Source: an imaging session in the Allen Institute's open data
# Cells in mouse area PM that signal a lone patch of dots, and others that signal its disappearance

A small patch of moving dots appears on a dark screen, stays for a second and vanishes. In the posteromedial visual area (PM) of this mouse, about one excitatory cell in ten fires while the patch is there. A second, smaller set stays nearly silent until it goes, and then gives some of the largest responses in the recording. When the same patch is surrounded by other moving dots, both sets lose most of their response, even if the patch moves against the flow.

The background then takes over. Many more cells report its direction, and PM distinguishes true common motion from random motion more sharply than primary visual cortex (V1) does. The mouse answers too, by changing its running speed. In this session the cortex had separate signals for a small patch alone and for the whole scene moving, while only a handful of cells picked out a patch moving against the scene.

## The circuit and the experiment

V1 feeds a ring of higher visual areas. Anatomy places PM and the rostrolateral area (RL) in a stream concerned with motion and action, and the lateromedial area (LM) nearer a stream concerned with objects. All four were imaged together for 69 minutes in a male mouse, four and a half months old, whose excitatory neurons carried the calcium indicator GCaMP6f.

There were 594 cells: 180 in V1, 145 in PM, 118 in LM and 151 in RL. Each area was sampled about 165 and 265 micrometres below the surface. Cells in the deeper PM plane were conspicuously large, 17.5 micrometres across against 13.2 in the plane above. Their size suggests layer 5 pyramidal cells, although the recorded depth is shallow for that layer.

The mouse had no task. It first saw small gratings that mapped receptive fields, then large gratings, a grey screen and a black screen. Then came 2,024 trials of moving dots, each lasting one second and followed by a half-second gap. Judging by the pupil, the dots were bright and the gaps dark. A trial showed a lone central patch, a uniform field of dots, or the patch on a background moving in another direction. The last two are called wide-field here. Coherence, the share of dots moving together, was 60% or 100%, and occasionally zero. The mouse ran on 91% of these trials, typically at 20 cm/s.

Receptive fields in PM and LM were scattered widely around the patch, most of them centred outside it. Those in V1 lay about 21 degrees to one side, so V1 mostly saw background and cannot be fairly compared with PM on its response to the patch. Below, response sizes are percentage rises in fluorescence, and "activity" means firing inferred from those rises.

## A background silences most of PM's patch cells

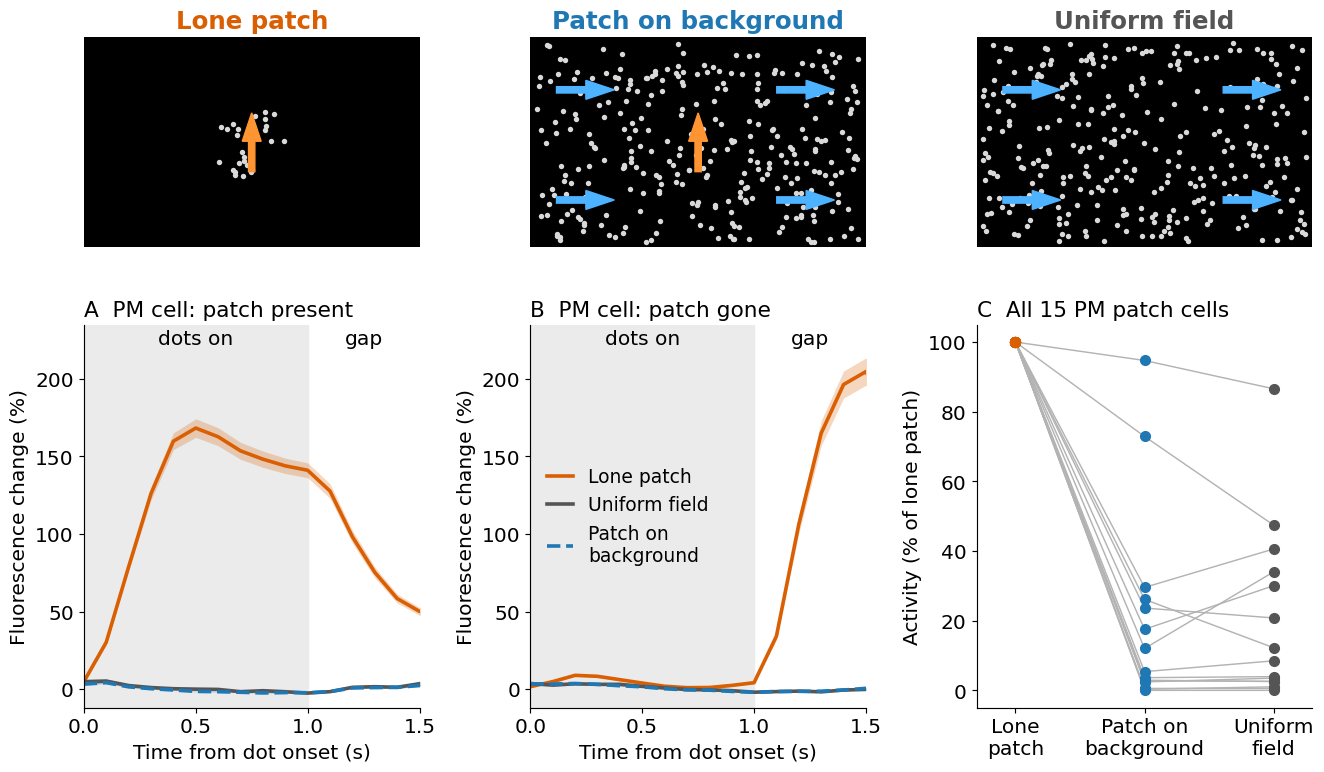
*Top: sketches of the three displays. Bottom: mean responses of two PM cells, leaving out trials that followed a lone patch, and the effect of the background on all PM cells driven by the lone patch.*

Fifteen PM cells responded clearly to the lone patch, ten of them in the deeper plane. Adding the background cut their activity to a median of 5% of its former level, measured on trials not used to pick the cells. Thirteen lost more than two thirds of it, while two were largely spared. The strongest cell gave a large transient on 87% of lone-patch trials and on none of 1,628 wide-field trials. The effect is not unique to PM: most of the few patch cells in LM also lost more than two thirds of their activity.

The suppression took almost no notice of relative direction. A background moving opposite to the patch silenced the cells as well as one moving only 45 degrees away from it, although four deep cells kept firing when the background took a direction they favoured. Nor did the patch have to move as a unit, since randomly moving dots drove the group equally well. These cells seem to signal something small and isolated, perhaps simply a bright, changing spot on a dark ground.

The background also brightens the screen and constricts the pupil, but the cells distinguished the displays within 0.2 seconds, before pupil size began to differ. When the mouse stood still, the patch drove them far more weakly, and the background cut the group's remaining activity to about a quarter.

The probable mechanism is surround inhibition. In mouse V1, somatostatin interneurons are driven more as a stimulus grows and suppress the pyramidal cells near them (Adesnik and colleagues, 2012). Inhibition pooled over all directions would give the broad veto seen in most of these cells. It could arise within PM or be inherited from its inputs.

## Other cells fire when the dots vanish

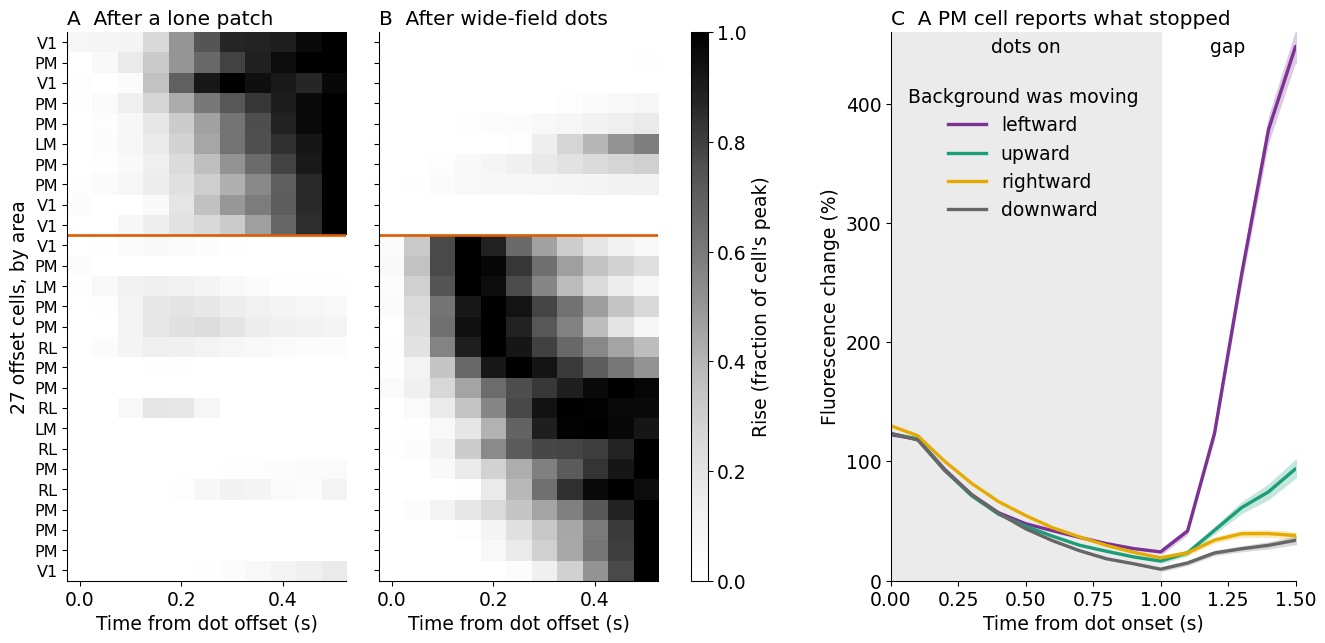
*A and B: each row is one offset cell. Those above the line prefer the end of a lone patch. C: a deep PM cell. Its falling signal during the dots is left over from the previous gap.*

Twenty-seven cells were more active in the gap than during the dots, and their fluorescence rose by at least 5% when the dots disappeared. No cell met this standard at randomly chosen times. These offset cells made up 10% of PM (14 of 145) and 3% of the other areas (13 of 449).

They were particular about what had ended. Ten preferred the end of a lone patch and seventeen the end of wide-field dots. Only three qualified for both. All the large responses to the patch's disappearance came from five PM cells, which rose by 85% on average after a lone patch and by 10% after the same patch on a background. The cell in the first figure gave a large transient after 76% of lone patches and after 0.4% of wide-field trials. Its own fluorescence rose about fifteen times as much as that of the surrounding tissue.

So the background largely removes the signal that the patch has gone, as well as the signal that it is there. One guess is that the patch cells recruit interneurons that hold the offset cells down, and the offset cells rebound on release. A background that silences the first group would leave the second with nothing to rebound from. Pyramidal cells in V1 of anaesthetised mice do rebound after artificially imposed inhibition (Shapiro and colleagues, 2025).

The evidence for such a link is weak here. When PM's patch cells fired more, its patch-offset cells fired more in the following gap (correlation 0.21 after allowing for running and time in the session). But general activity in V1 predicted the offset response about as well (0.18), so shared fluctuations in arousal or gaze could produce the correlation.

## Offset responses keep a trace of the motion

Twelve of the seventeen wide-field offset cells responded differently according to the direction that had just stopped. Averaged over the later part of the gap, the deep PM cell in the figure rose by 276% after leftward motion and by 16–50% after the other three directions. It was almost inactive during all four. Its response did not depend on a change of gait, since it still reached 244% after leftward trials on which the mouse barely changed speed.

The offset cells also differed in timing. Seven reached half their peak within 0.13 seconds, and all seven lay in the upper planes. The eight in deep PM took a median of 0.32 seconds, and most were still climbing when the next trial began. Slower calcium signals in large cells may account for some of that difference.

Steady darkness did not drive them. During the black screen, the typical offset cell had only 4% of its activity in the gaps. Seven also fired at the end of gratings, which should leave average brightness unchanged. For the others, sudden dimming may be part of the trigger, though dimming cannot explain a preference for direction.

A rise before a regularly timed stimulus can look like anticipation. Here the trial order was random and the rise depended on the stimulus just past, which favours an after-effect. Experiments that varied the timing reached a similar conclusion about ramping activity in mouse visual cortex (Huang and colleagues, 2026). Release from direction-tuned inhibition would explain both the silence during motion and the selective burst afterwards.

## V1 responds well to random dots, while PM prefers them to move together

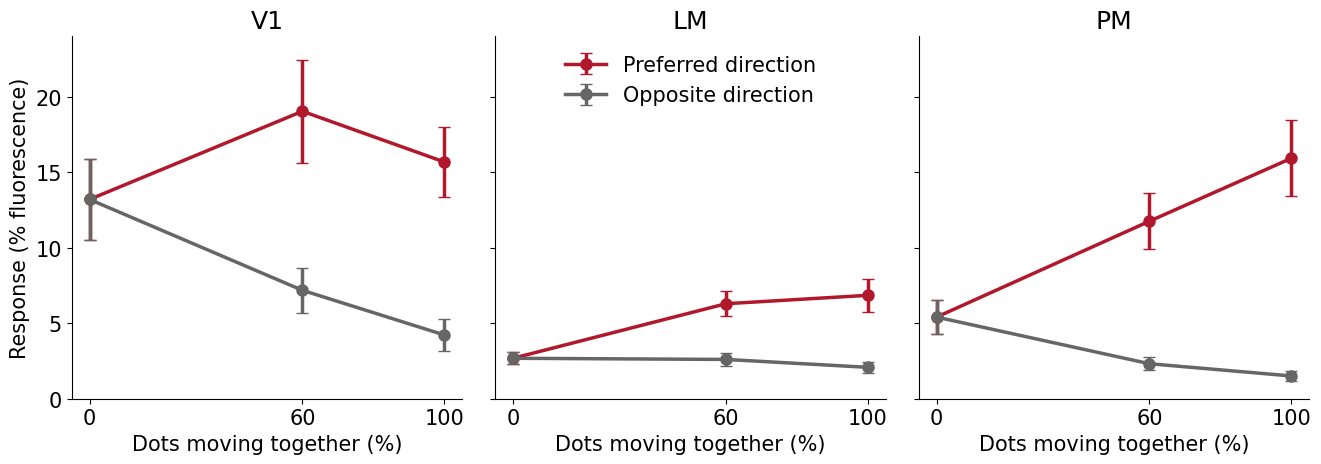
*Mean responses of direction-tuned cells to wide-field dots, allowing for fluorescence left from the previous trial, with standard errors across cells. Preferred directions were chosen on separate trials.*

Tuning for the direction of the background was common: 62% of cells in V1, 54% in LM and 75% in PM. These cells stayed tuned after allowing for running and for fluorescence from the surrounding tissue. Much of the tuning was weak. Direction explained more than 5% of the variation across trials in only 93 cells. Deep PM stood out, with 24 of its 50 cells in this strongly tuned group.

V1 and PM depended differently on coherence. Tuned V1 cells already rose by 13% on average to dots with no common direction. Motion in their preferred direction raised this to 19% at partial coherence, but only 16% at full coherence. Full coherence in the opposite direction lowered it to 4%. Across all directions, 75 V1 cells responded significantly more to partly coherent than to fully coherent dots, and only six did the reverse.

Tuned PM cells responded less to random dots. Their responses grew from 5% to 12% to 16% as coherence in the preferred direction increased. Random dots thus gave 84% of the fully coherent response in V1, and just over a third in both PM and LM. The V1 average leans on six very active cells. In the median cell, random dots evoked 53% of the fully coherent activity in V1 and 36% in PM.

The split was not absolute. At their preferred direction, 40 PM cells favoured full coherence and 14 favoured partial coherence. In V1 the counts were 9 and 18.

Stronger responses to coherent motion in PM than in V1 are known (Sit and Goard, 2020). Pooling is one likely reason. A V1 cell with a small receptive field probably finds a few suitable dots in any random display, and a uniform field may recruit more suppression. A PM cell that pools over space and subtracts opposing directions would partly cancel the random dots. With one imaging site per area, however, differences in the part of the visual field sampled could also contribute.

## Only a few cells pick out a patch moving against the flow

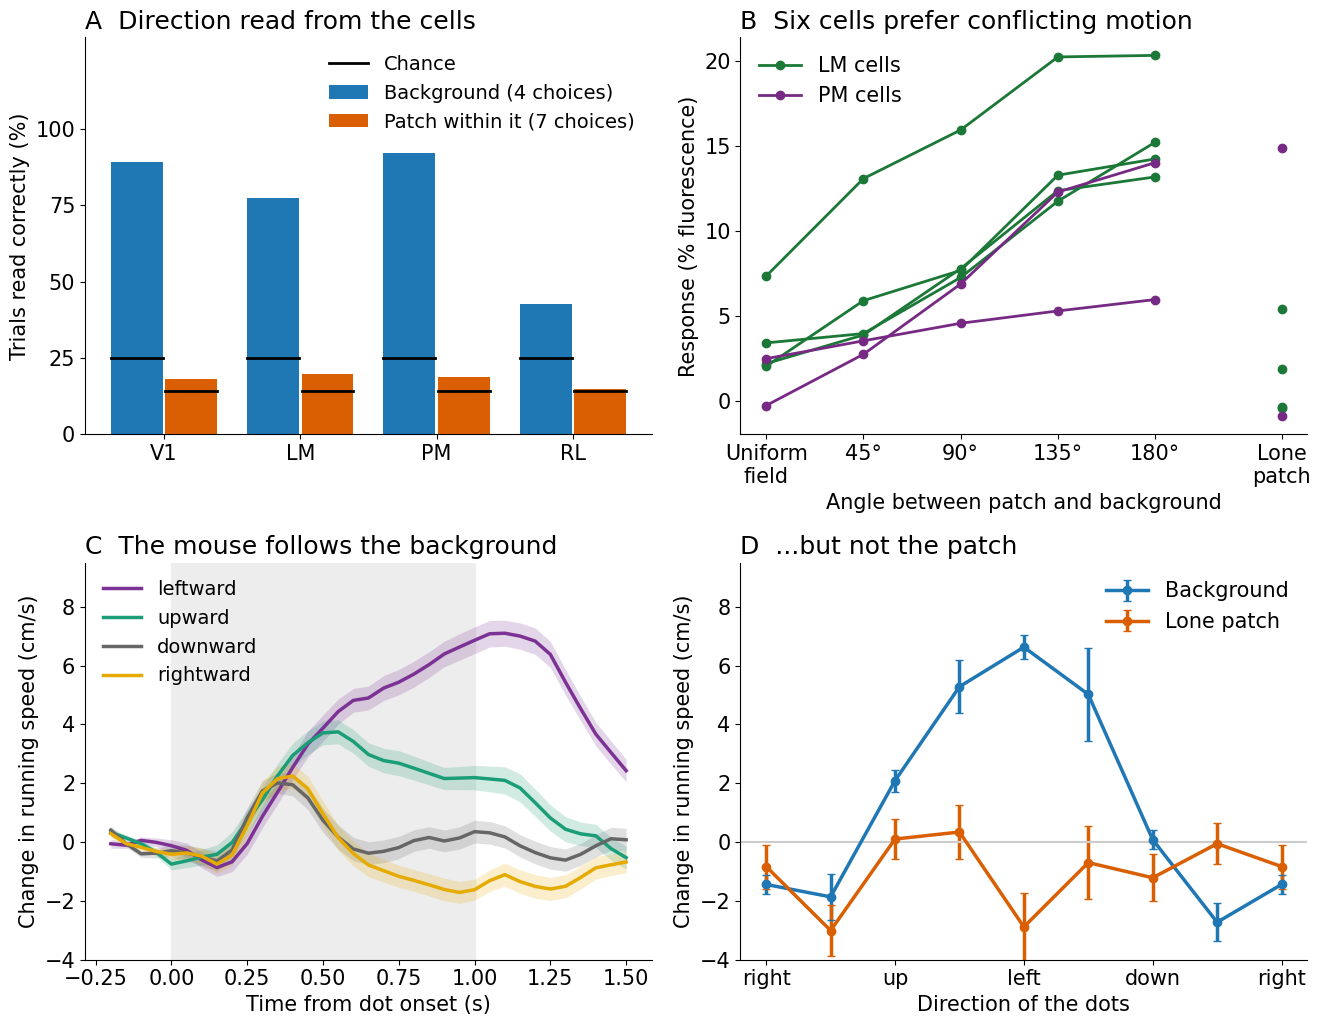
*A: how well each area's activity identifies direction on held-out trials. B: the six cells that most reliably preferred a patch moving against its background. C and D: changes in running speed with fully coherent dots.*

The whole population identified which of four directions the background took on 98% of trials. PM alone reached 93%, V1 90% and LM 79%. The direction of the embedded patch could be read on only 21% of trials, where chance was 14%. Twenty-nine cells were sensitive to that direction, against about six expected by chance.

Compared with a uniform field, a patch that disagreed with its background more often lowered firing than raised it. Thirty-two cells fired less, including 11 of the 50 deep PM cells, and only seven fired more. The simplest explanation for the fall is that these cells sum motion over a wide region, and the patch replaces some of the dots they prefer.

Yet a few cells clearly signalled relative motion. Six, four in LM and two in PM, responded more and more as the angle between patch and background widened. On average they rose by 3% to a uniform field and by 14% when the patch opposed it, and the preference held in both halves of the session. Cells picked this way on half the trials still doubled their response on the rest. Five of the six responded little to the lone patch, whereas a random field drove the group well (10%). They may be held down by a surround that acts most strongly when everything moves the same way.

Such cells may be undercounted. Few mapped receptive fields sat squarely on the patch (26 of 168), and even the lone patch's direction was read poorly, at 24% against a chance level of 12.5%.

## The mouse's running follows the background

Although nothing was asked of it, the mouse sped up by 6.7 cm/s when a fully coherent background moved leftward, about a third of its usual speed. It slowed by 1.2 cm/s for rightward motion. Oblique directions acted like their leftward or rightward component. The effect was still present at full strength in the last quarter of the dot trials. The direction of a lone patch made no reliable difference.

With the usual screen arrangement, leftward means from back to front. The mouse would then be speeding up when the world appears to overtake it, as if to hold its place. Head-fixed mice are known to steer reflexively in response to moving dots (Kirkels and colleagues, 2018). On a disc, an attempt to turn could also register as a change in speed.

Running did not create the cortical direction signal. That signal was strong by 0.2 seconds, whereas speeds for leftward and rightward motion separated at about 0.45 seconds. Direction could still be read on 86% of trials when the mouse stood still. Conversely, stronger early firing in PM's leftward cells did not predict a larger acceleration. Cortex and legs may receive the motion signal in parallel, with the reflex running through subcortical pathways, though so few cells are a weak test.

Running did go with larger responses. On the 117 stationary trials, strongly tuned cells gave a median of 42% of their running response. Offset cells had about 20% of their running activity, and PM's patch cells only 14%. Arousal changed along with running, and the eye shifted sideways, which would move the patch on the retina, so the cause is uncertain.

## Most responses fade within a second, but preferences last the hour

By the end of a single presentation, the summed activity of strongly tuned cells fell to 44% of its early level in PM, 54% in V1 and 81% in LM. These differences reflect the most active cells. The median cell kept 50–60% in all three areas, and nearly a quarter of cells built up instead of fading.

No adaptation specific to direction survived the half-second gap. A preferred direction shown twice in a row evoked 104% of the activity it evoked after a different direction. This fits a quickly recovering process, such as short-term synaptic depression or delayed inhibition.

Preferences hardly moved over the 51 minutes of dots. Of 65 cells clearly tuned in the first quarter, 61 preferred the same direction in the last. A readout fitted to the first quarter was still 95% correct at the end.

Response size was less stable. Strongly tuned V1 cells ended at a median of 72% of their starting response. Those in PM and LM ended at 88%, a change too variable to be significant. The V1 decline remained at matched running speeds and may be slow adaptation, but the mouse's eye also appeared to narrow late in the session.

## Most RL cells ignored the dots

Only 8 of the 151 RL cells rose by at least 5% during or after any kind of dot display. The same standard was met by 73% of cells in V1, 55% in PM and 38% in LM. The typical RL cell changed by about half a percent, small enough to come from surrounding tissue.

Most of the other 143 RL cells were working, since 112 produced at least ten clear calcium transients. About half varied weakly with locomotion, 26 rising and 51 falling. RL as a whole identified the background's direction on 43% of trials, no better than running speed alone did (42%). This signal came late and was undetectable when the mouse stood still, so it may reflect the mouse's own response to the dots. Speed is not the whole explanation, because RL still scored 38% after allowing for it.

Only six RL cells had a mappable receptive field. RL borders somatosensory cortex, and this site may have sampled that border or a part of visual space away from the screen. Its silence should not be taken as typical of the area.

## What one session can support

The patch cells, offset cells and relative-motion cells are small groups in one running mouse, at one site per area. Their responses repeated over hundreds of trials, but their frequency in other animals is unknown. The main open question is whether the patch cells and their offset counterparts care about size or about brightness, because the background changed both. A patch shown on a still, equally bright texture would help separate the two. Recording membrane voltage would show whether the cells that report a disappearance were being held down while the patch was there.

